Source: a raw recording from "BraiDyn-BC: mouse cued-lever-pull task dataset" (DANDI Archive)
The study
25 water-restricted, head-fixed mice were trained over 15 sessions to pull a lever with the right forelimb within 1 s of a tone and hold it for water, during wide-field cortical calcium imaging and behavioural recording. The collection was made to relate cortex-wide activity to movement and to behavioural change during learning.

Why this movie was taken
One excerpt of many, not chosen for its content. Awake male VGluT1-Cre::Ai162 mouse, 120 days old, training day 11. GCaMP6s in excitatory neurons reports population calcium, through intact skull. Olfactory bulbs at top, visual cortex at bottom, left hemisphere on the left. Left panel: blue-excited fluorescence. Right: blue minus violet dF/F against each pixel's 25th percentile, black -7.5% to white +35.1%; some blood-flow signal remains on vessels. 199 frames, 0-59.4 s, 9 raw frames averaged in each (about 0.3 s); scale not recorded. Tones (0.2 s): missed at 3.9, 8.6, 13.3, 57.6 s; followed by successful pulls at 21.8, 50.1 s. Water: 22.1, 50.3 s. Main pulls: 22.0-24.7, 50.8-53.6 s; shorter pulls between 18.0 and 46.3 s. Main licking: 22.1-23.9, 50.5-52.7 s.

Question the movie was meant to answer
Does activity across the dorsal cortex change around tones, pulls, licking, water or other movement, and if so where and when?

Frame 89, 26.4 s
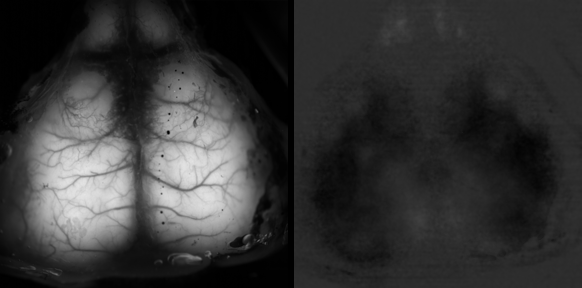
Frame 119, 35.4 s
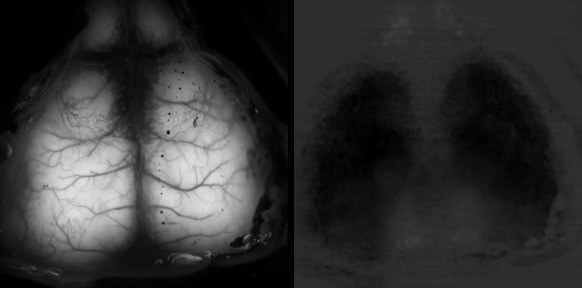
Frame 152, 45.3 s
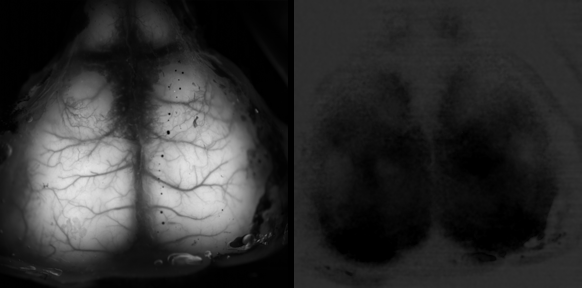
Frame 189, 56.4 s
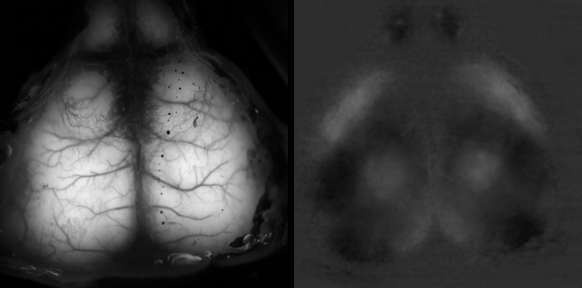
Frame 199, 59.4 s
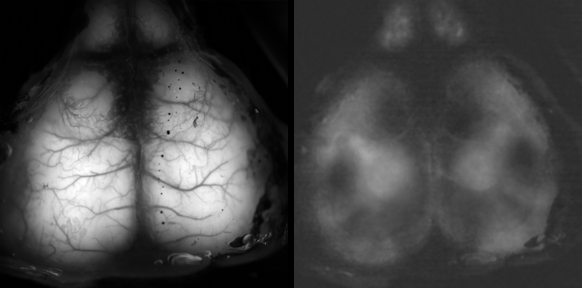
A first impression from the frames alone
A self-paced pull rhythm timed from pull onset, not from release, probably postponing the tone the mouse is waiting for. Pull onsets at 28.3, 32.7, 37.1, 41.5, 45.8 and about 50.2 s are 4.4, 4.4, 4.4, 4.3 and 4.4 s apart, and the kymograph shows one cortical wave per cycle. The release-to-next-pull gaps (3.4, 2.9, 3.6, 3.6, 3.9 s) are much less regular, because pull durations differ (1.0, 1.5, 0.8, 0.7, 0.5 s). The interval therefore seems to run from onset, as if an internal clock or a recurring cortical state starts each pull whenever the last one ended. No tone sounds between 21.8 and 50.1 s. Tones elsewhere come 3.3-4.0 s after a release (18.5 to 21.8, 46.3 to 50.1, 53.6 to 57.6 s), so uncued pulls probably reset the task timer and most pulls pre-empted the tone. The last gap was the longest, and that pull fell about 0.1 s after the tone, probably too soon to be triggered by it. The pull times come from the behavioural record, the waves from the frames; the clock and the reset rule are inference from six pulls.

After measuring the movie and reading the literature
Regular 4.4-s pulls, but the clock is unproven
In one minute of one recording a mouse waiting for a tone made six main lever pulls about 4.4 seconds apart, each with a wave of cortical activity, but this depends on leaving out a brief pull, none of four other recordings shows it, and the tone-postponing rule is a published part of the task.

The deciding test, pull timing over the whole 30-minute lever record, could not be run. The tests available in one-minute clips mostly go against a clock started at pull onset, though they are weak.

A thirsty mouse waiting for a tone pulled its lever repeatedly without being cued. Six main pulls, at 28.3 to 50.2 s, are spaced 4.3-4.4 s, and 6 of 6 carry a bilateral limb/trunk wave rising within about 0.2 s of onset. In this run, longer pulls are followed by shorter waits (slope -0.97).

The list is selective. The record holds another pull at 30.4 s. Including it gives 2.1, 2.3, 4.4, 4.4, 4.3 and 4.4 s, and onset timing is no more regular than release timing (SD 1.13 and 1.06 s). That pull starts no new wave. Dropping all momentary pulls keeps four 4.3-4.4 s intervals but also removes 50.2 s, so the last becomes 5.0 s; merging close pulls restores all five, yet over the clip onsets are not more regular than gaps. The pull at 50.2 s also follows a tone by 0.1 s.

Statistics point both ways. The permutation test gives p = 0.017 for the chosen run and 0.083 from 32.7 s. Simulated release timing gives four matching intervals in 0.5-4% of records, and resampling other movies 0.04%. The run is unusually regular, but that does not show what starts the clock.

0 of 4 other movies with enough pulls show onset timing. Two list bouts rather than pulls, so they are weak tests; in one, uncued gaps look release-timed (SD 0.42 against 2.46 s).

The reset rule is true and published: a pull in the 3-4 s interval extends it by another 3-4 s. In 16 of 16 cases a tone following a pull came 3.3-4.1 s after release.

Anterior cortex leads 3 of 6 main pulls by 0.7-1.2 s and the others hardly, so it is a poor clock; before two earlier pulls the limb area led too. This may be preparation; no cause was tested.

Frame averaging hides order below 0.3 s but cannot create the pull spacing; picking one run from an excerpt could.

The best reading is premature pulling near the expected tone interval, with pull-related activity. Mitelut et al. (PMC9671502) found pulls paced at a 3 s lockout and oscillations likely enforced by repeated pulls. Only the onset timing would be new, and it remains unproven.

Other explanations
1. A clock started at pull onset (the reader's). For: SD 0.04 s and slope -0.97 in the chosen run; four uncued intervals survive dropping momentary pulls everywhere. Against: the 30.4 s pull; a tone inside the last interval; onset no more regular than gap over the clip; 0 of 4 other movies, though two are listed as bouts. About 15%.
2. A recurring cortical state starts each pull. For: anterior cortex reaches half-height 0.7-1.2 s before 3 of 6 main pulls (32.7, 37.1, 50.2 s), at 49.0-49.3 s before the 50.1 s tone; at the earlier 18.0 and 22.0 s pulls even the limb area led by 0.3-0.7 s; waves also occur without pulls in the first 17 s. Against: anterior lead is only 0-0.2 s at the other three, so its rise intervals are 3.3-5.3 s, less regular than the pulls; in the run the limb area rises with or just after the pull; wave intervals over the clip have CV 0.35. About 10%.
3. Blood flow, display or excerpting. Blood flow: the left panel has the same waves, but it is not blood-flow free and the violet trace is not available alone. The midline vessel flash at 28.5 s is local. Averaging 9 raw frames blurs cortical order below 0.3 s but cannot make the pull spacing, which comes from the lever record rounded to 0.1 s. Choosing one run from a 60 s excerpt of a 30 min session can make a chance run look like a rule. Display or blood-flow origin of the waves under 3%; chance run is part of the main reading.
4. Last pull not triggered by the tone. Undecided: lag 0.1 s, while 3 cued pulls elsewhere have 0.2 s.

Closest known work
Nearest: PMC9671502 (opened, passages; Mitelut et al., eLife 2022). Head-fixed mice, wide-field calcium imaging, self-initiated lever pulls with a 3 s lockout. Inter-pull intervals, timed from pull initiation, peak at 3 s in four of six mice; the authors say neural oscillations are likely enforced by repetitive recent pulls; session-average power peaks at 0.2-0.6 Hz. Same: pulls paced near the imposed interval, with matching cortical waves. Differs: no tone, no onset-versus-release test in the passages read. Left as new: only the unproven onset timing in a cued task.
PMC12307678 (opened): source; same task, reset rule and pull-locked activity; no pull-rhythm analysis seen.
PMC2276225 (opened, passages): rats timing presses under a 5 s low-rate schedule in which early responses restart the timer; no cortical imaging.
PMC13738511 and PMC13746218 (opened, abstract only): phase of a spontaneous cortex-wide mode at a randomly timed cue predicts whether mice pull; no pull rhythm in the abstract; dataset not identifiable from it.
PMC11759285 (not opened; abstract): rats and mice adapt timing to fixed intervals rapidly.

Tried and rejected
Could not be run: whole-session lever record, task code, lever movement below 1 mm, separate violet trace. Artefacts: repeated frames and saturation, negative. Limb wave at 30.4 s: none; the same measure finds waves at 6 of 6 main pulls. Onset clock elsewhere: 0 of 4, and not under uniform drop or merge rules (with merging at 0.7 s the 30.4 s pull stays). Cortical wave peaks as a clock: CV 0.35-0.60 in 6 of 6 movies. Correction to my first report: it said 15 of 15 tones, omitting one after a pull at the start of a clip (now 16 of 16), did not say that two movies list bouts, and left out the resampling test that favours the reader. Searches found no onset-versus-release test in this setting.

